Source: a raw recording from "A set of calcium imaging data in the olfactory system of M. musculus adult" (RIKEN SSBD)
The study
In vivo two-photon GCaMP imaging of sensory neurons, their axon terminals in olfactory bulb glomeruli, and mitral/tufted cells, comparing activity during nasal airflow and during odors at several dilutions.

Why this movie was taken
It is one trial of a concentration series in which octylamine, 'Pna' (probably phenethylamine) and no-odor blanks were given, so that trials can be compared across odors and dilutions. This trial is labelled Pna 1:100 (odor and dilution inferred from the file label). The mouse was tracheotomized, with artificial sniffing at one cycle per 0.6 s (inferred). The signal is GCaMP3 (brighter when calcium rises) in mitral/tufted cells, inferred to be their dendrites in glomeruli. Both panels show the same 509 x 24 µm strip. Top: gray fluorescence, lightly smoothed. Bottom: dF/F against the mean of 48-53 s, blurred by 4 µm; black no change, red +30%, yellow +80%, white +150% or more, blue -25%, cyan -50%. There are 207 frames, 0.106 s apart, each the mean of 3 scans, covering 48.0-69.8 s of a 73 s recording. Odor onset, about 55 s, is only inferred from sampled trials of the series; offset is not given. No motion or bleaching correction; detector offset not subtracted.

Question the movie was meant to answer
Does mitral/tufted cell calcium change during this odor trial, and if so where along the strip, when and in which direction?

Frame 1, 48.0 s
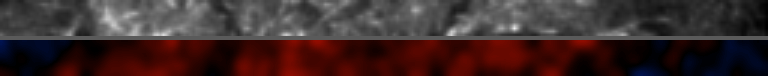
Mitral and tufted cells are the olfactory bulb's output neurons. Each usually sends one apical dendrite into a single glomerulus, where sensory axons sharing one odorant receptor release glutamate onto its tuft, while periglomerular and short-axon cells adjust that drive, largely through inhibition. Spikes and synaptic input raise dendritic calcium, which GCaMP3 reports over hundreds of milliseconds. The strip probably crosses several glomeruli: bright, tangled processes fill its middle, interrupted by darker gaps that could be vessels, cell bodies or glomerular borders, though the narrow view does not settle which.

Artificial sniffing draws air through the nose every 0.6 s, and in other work airflow alone activates sensory axons in about half of glomeruli, partly through receptor-dependent mechanical sensitivity (PMC13116878). The coming odor, probably phenethylamine, an amine, tests whether particular tufts are excited or suppressed beyond this rhythm.

The cells are now in the pre-odor state but not silent. Calcium across the broad central stretch sits slightly above its own baseline average, roughly 8 to 10%, while both ends lie near or slightly below theirs. Such a shared rise probably catches an airflow-linked or spontaneous wave of activity, but one frame cannot exclude slight movement or early bleaching, and the dim ends give noisy ratios.

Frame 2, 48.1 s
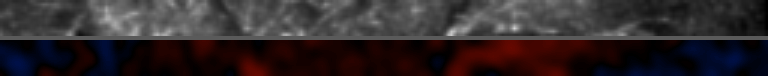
The dendrites across most of the central stretch fall back toward their baseline average within about 0.1 s, from roughly 8-10% above it to about 1-4%. The processes beyond the sharp dark gap keep much of their elevation, about 7%, so the drop is uneven along the strip.

If this is calcium, the tufts are probably between bouts of airflow-driven or spontaneous input: glutamate release wanes, and calcium is pumped out and buffered. Neighbouring glomeruli could then differ because each receives its own receptor-specific input and local inhibition. However, GCaMP3 usually takes hundreds of milliseconds to decay, so so quick a fall may also include frame-to-frame noise or slight tissue movement. Two frames cover only a sixth of a sniff cycle and cannot establish a rhythm. Slow bleaching, raised earlier, explains this abrupt, patchy drop poorly. The inferred odor onset is still about 7 s away, so this is pre-odor variability.

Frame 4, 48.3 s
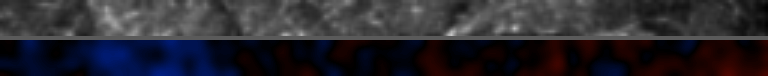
The tufts are still settling before the odor, and they do so region by region. Within 0.1 s the dendrites in the bright stretch on the near side of the oblique dark gap drop about 6-7% below their average, and they stay there at 48.3 s, with the deficit ending close to that gap. The middle stretch hovers around its average, while the group beside the sharp dark gap, which had stayed elevated, now fades almost to its own. The dim far end edges slightly above its average.

A deficit that holds for two frames and stops near a gap fits one glomerulus, or neighbouring ones, in a quieter phase than the rest. That need not mean inhibition: the baseline averages about eight sniff cycles, so any trough between inputs reads negative. Less glutamate release, more periglomerular inhibition or both could produce it. The processes stay nearly in place, though a small focal shift could still contribute.

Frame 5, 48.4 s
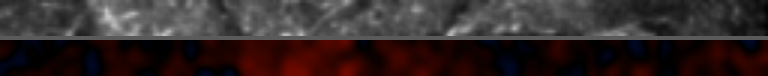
Calcium in the tufts is rising again on both sides of the oblique dark gap. The bright stretch on its near side recovers from about 7% below its average to slightly above it, while the dendrites just beyond the gap climb from their average to about 8% above. Farther along, most of the strip stays within about 10% of its average.

Because both sides gain by similar amounts, a drive they share, such as airflow input returning, explains this rise better than one glomerulus acting alone. That weakens the earlier reading of the deficit as a single glomerulus in a quiet phase. Glutamate release could lift calcium within 0.1 s, but the low-to-high swing is about as large as the earlier frame-to-frame changes, so noise or a slight focal shift remains plausible. The rapid recovery also argues against bleaching or lasting inhibition. With less than one sniff cycle seen, no rhythm is established.

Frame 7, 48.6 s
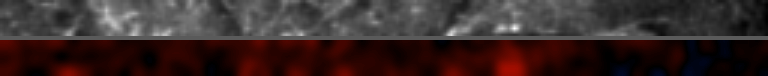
The tufts now show a local calcium rise on top of a weak, widespread one. In the bright processes just beyond the sharp dark gap, apparently the group that stayed elevated at 48.1 s, calcium climbs over two successive steps, from about its average or slightly below to roughly 20% above. The puncta there brighten without obviously shifting, so a small synaptic or spike-driven calcium entry is more likely than movement, though a slight focal change cannot be excluded.

Elsewhere, the near-side stretch rises slightly above average by 48.5 s, while the stretch beyond the oblique gap eases from its earlier peak. The dim far end stays near or a little below average.

This group was last elevated about 0.5 s ago, close to one 0.6 s sniff cycle. Airflow-driven glutamate release could therefore be returning, with local differences in input or inhibition setting its strength. One recurrence is only suggestive, and the inferred odor onset is still over 6 s away.

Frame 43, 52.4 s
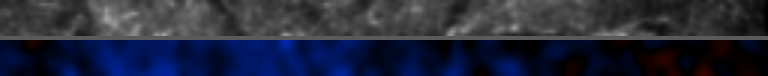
The mitral/tufted tufts remain in their fluctuating pre-odor state, with no sign of a lasting change. Most of the strip is now about 3-9% below average, but this is one phase of a swing that has recurred about every 0.60 s. In its latest cycle, a similar deficit at 51.8-51.9 s gives way to a peak at 52.1 s, when the bright stretch before the oblique gap reaches about 10% above average, and dips again after 52.3 s.

That regular spacing strengthens the case for a sniff-locked drive, probably airflow-evoked glutamate release. A no-odor trial of the series shows the same rhythm, so it needs no odor. The swing averages about 17 percentage points before the oblique gap, 11 between the gaps and only 4 beyond the sharp gap, so glomeruli may differ in airflow input. Yet each fall takes only about 0.3 s, fast for GCaMP3; the processes hardly shift sideways, but sniff- or breathing-linked movement through focus could contribute.

The puncta beyond the sharp dark gap join this swing only weakly, so their rise at 48.6 s was probably sporadic rather than a response to every sniff, as I had suggested.

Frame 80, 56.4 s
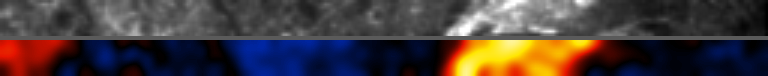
The mitral/tufted dendrites beyond the sharp dark gap are now strongly excited, almost certainly by the odor: their calcium jumps from baseline at 55.5 s to about 50% above average by 55.8 s, and a no-odor trial of the series shows no such rise. It dips to about 30%, then climbs to roughly 70% by 56.4 s, over 100% in the brightest processes. The same processes brighten in place over about 90 µm with clear borders, which fits one glomerulus whose receptor binds the odor. Glutamate from successive sniffs probably adds up because calcium does not fully clear between them.

Dendrites at the near end rise later and more weakly, to about 20%, while the far end barely changes. As the first tuft fires, the stretch before the oblique gap loses its expected sniff peak near 55.7 s and falls to 18% below average, deeper than its usual troughs, before nearly recovering. Between the gaps calcium stays about 7-13% below average for the whole cycle. Lateral inhibition could do this, but so could weaker sensory input: in other work, suppression of these cells nearly always came with less glutamate (PMC8059884). Bleaching would not reverse within a cycle; focal movement remains possible.

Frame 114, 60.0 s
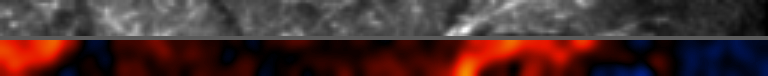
The glomerulus beyond the sharp dark gap has lost most of its odor response but has not returned to baseline. Its dendrites, at roughly 70% above average at 56.4 s, now swing between about 6% and 23% through the latest sniff cycle. The rise stays highest beside the gap, while a patch inside returns to baseline, so the decline is uneven among processes. Sensory adaptation, presynaptic inhibition of the axon terminals or the odor ending could each reduce the glutamate drive; with offset unknown, this tuft alone cannot separate them.

The near-end dendrites do the opposite, going from about 20% to 22-35% and staying raised throughout the cycle. Probably they belong to another glomerulus with slower, longer-lasting input, since a shared loss of drive would not spare them; their continued excitation also makes it less likely that the odor has ended.

The stretch before the oblique gap is back to its pre-odor swing about its average. Between the gaps, calcium no longer stays low but swings from about 7% below average to 4% above. That recovery argues against bleaching as the cause of the earlier deficit and fits inhibition easing, or sensory input returning, as the strong response fades, though a reversible focal shift remains possible.

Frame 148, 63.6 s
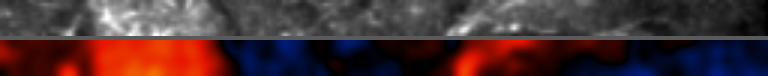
An abrupt, strip-wide calcium rise divides this interval, and the glomerulus just before the oblique gap has led since then. At 61.5-61.7 s its dendrites jump from about 8% to 51% above average, while the near-end and first-responding tufts also rise and even the quiet far end briefly gains about 18%. This comes about 6 s after the first odor response. Similar steps follow the first response by about 6 s in three other odor trials, and the blank shows a weaker one near 60.9 s. Odor shutoff is therefore the likeliest trigger: an off-response, perhaps joined by a mechanical airflow jolt or a brief focal shift.

What follows is glomerulus-specific. The tuft before the oblique gap stays raised, pulsing between about 8% and 37% with each sniff. Its swing has grown only modestly from its pre-odor 17-19 percentage points, so the lasting elevation is the main novelty; rebound excitation or lingering odor could sustain it. The near-end dendrites peak at 43% at 61.8 s, then collapse to about 3% by 62.6 s, as expected if their odor drive ended. Those beyond the sharp gap fall back to a 5-22% swing, highest beside it.

Between the gaps, calcium again runs about 10% below average at troughs and near average at peaks. As the first responder is weak, inhibition from that tuft explains this poorly; inhibition from the newly active neighbour is possible.

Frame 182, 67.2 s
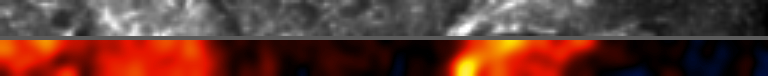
The two glomeruli that responded first to the odor have become active again, several seconds after its probable end. Both climb gradually from about 64 s and step up together near 66.5 s. The near-end dendrites go from about 5-10% to 35-40% above average, and those beyond the sharp gap from about 10% to 35-45%, reaching 60-80% in the brightest processes, over about the same stretch as at 56.4 s. Both stay raised through the whole sniff cycle, dipping less than 10 percentage points, so calcium entry is probably sustained.

The glomerulus before the oblique gap still swings from about 10% to 32-40% each sniff, showing that neighbouring tufts can follow different time courses under the same airflow. Lingering odor, a slow off-response, or persistent firing supported by excitation within each glomerulus could explain the return. In more dilute trials of the series these two glomeruli are near baseline by now, so the high concentration probably matters. Slow focal drift is possible, but the processes stay in place.

Between the gaps, calcium goes from about 7% below average to 5% above while all three neighbours are active, further weakening steady lateral inhibition as the explanation.

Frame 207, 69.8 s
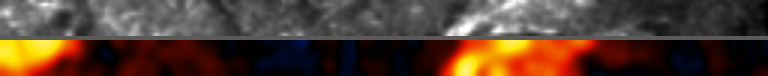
The near-end glomerulus and the one beyond the sharp dark gap are now in a sustained excited state. Near-end dendrites climb from roughly 33% to 66% above average, about 90-100% in the brightest processes, their highest in these notes, and in the last second they barely dip with the sniff. Those beyond the gap rise to about 60%, but still swing down to about 43% and back over a cycle, a ripple much like that at 58-60 s, so they keep following each sniff on a raised level. Continued glutamate input, or excitation spreading among tufts within each glomerulus, could keep calcium entering faster than it clears. If the odor ended near 61.5 s, this is after-odor activity, though lingering odor is not excluded.

The glomerulus before the oblique gap remains phasic, rising from about 8% to 28% at 69.5 s and falling back by 69.8 s. The stretch between the gaps peaks with it, swinging from about its average to 13% above, so shared airflow drive or sniff-linked movement may contribute. Strong neighbours again bring no deep suppression there. The far end stays near baseline, so the lasting excitation is local, unlike bleaching.

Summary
Each mitral/tufted cell usually sends an apical dendrite into one glomerulus, where receptor-specific sensory axons excite it and local interneurons inhibit it. Calcium in these tufts, reported by GCaMP3, swung weakly every 0.60 s from 48 to 55 s, by about 17 percentage points before the oblique gap and less elsewhere, probably airflow drive plus perhaps some focal movement. At about 55.6 s calcium rose abruptly in the tuft beyond the sharp dark gap, reaching roughly 70% above average at 56.4 s, while the stretches before and beyond the oblique gap dipped 10-18% below theirs. The near-end tuft rose more slowly, to 20-35%. The first tuft declined to a sniff-rippled 2-23% near 60-61 s. At 61.5-61.7 s the whole strip rose briefly, even the far end by about 18%; this was probably odor shutoff. The tuft before the oblique gap jumped to 51% and then pulsed between about 8 and 40%, while the near-end tuft collapsed to about 3% by 62.6 s. From 64 s the near-end and first tufts recovered, stepped up together near 66.5 s, and ended at about 66% and 43-60%. The far end stayed near baseline.

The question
Yes: mitral/tufted calcium changes during this trial, mainly upward and in separate regions, probably individual glomeruli. The clearest rise is beyond the sharp gap from 55.6 s, followed by the near end. The tuft before the oblique gap first dips, recovers, then switches on at 61.5 s; the 69.8 s frame shows late excitation beyond the sharp gap and at the near end. A blank trial of the series shows the sniff rhythm and minor shifts but none of these large rises, so they depend on the odor. Decreases are smaller; the dip at 55.5-57 s exceeds the usual sniff troughs and is absent from the blank, but focal movement is not excluded. Valve times are unrecorded. A strip-wide step follows the first response by about 6 s in all four odor trials examined, suggesting that odor ends near 61.5 s here.

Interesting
First, the near-end and first tufts are excited twice, with the second rise beginning 2-3 s after the probable odor end. Trials at 1:2700 and 1:8100 activate the same tufts once, and their calcium is back near baseline by about 67 s, so a high dose may matter. Lingering odor, a slow off-response or persistent network activity could explain it. I am confident of the two phases, not the cause. Recording valve timing and odor concentration, and varying pulse length, would separate these.

Second, the first tuft keeps a similar sniff ripple at 58-61 s and after 67 s, about 15 and 12 percentage points, while its mean level rises from about 15 to 50%. Sniff-following and a sustained drive may therefore add together rather than replace each other. I am moderately sure, since slow GCaMP3 decay or saturation could shrink pulses. Imaging glutamate release, or recording spikes while changing sniff rate, would test it.

Third, the tuft before the oblique gap dips as the odor arrives and switches on within 0.2 s near its probable end, staying on for at least 8 s. Brief, weaker rises there at a similar moment in the dilute trials fit an off-response that grows with dose. The cause could be rebound from inhibition or lingering odor; I have low confidence in either. Blocking inhibition locally while imaging the sensory terminals, with a second reference color to remove focal movement, would help decide.

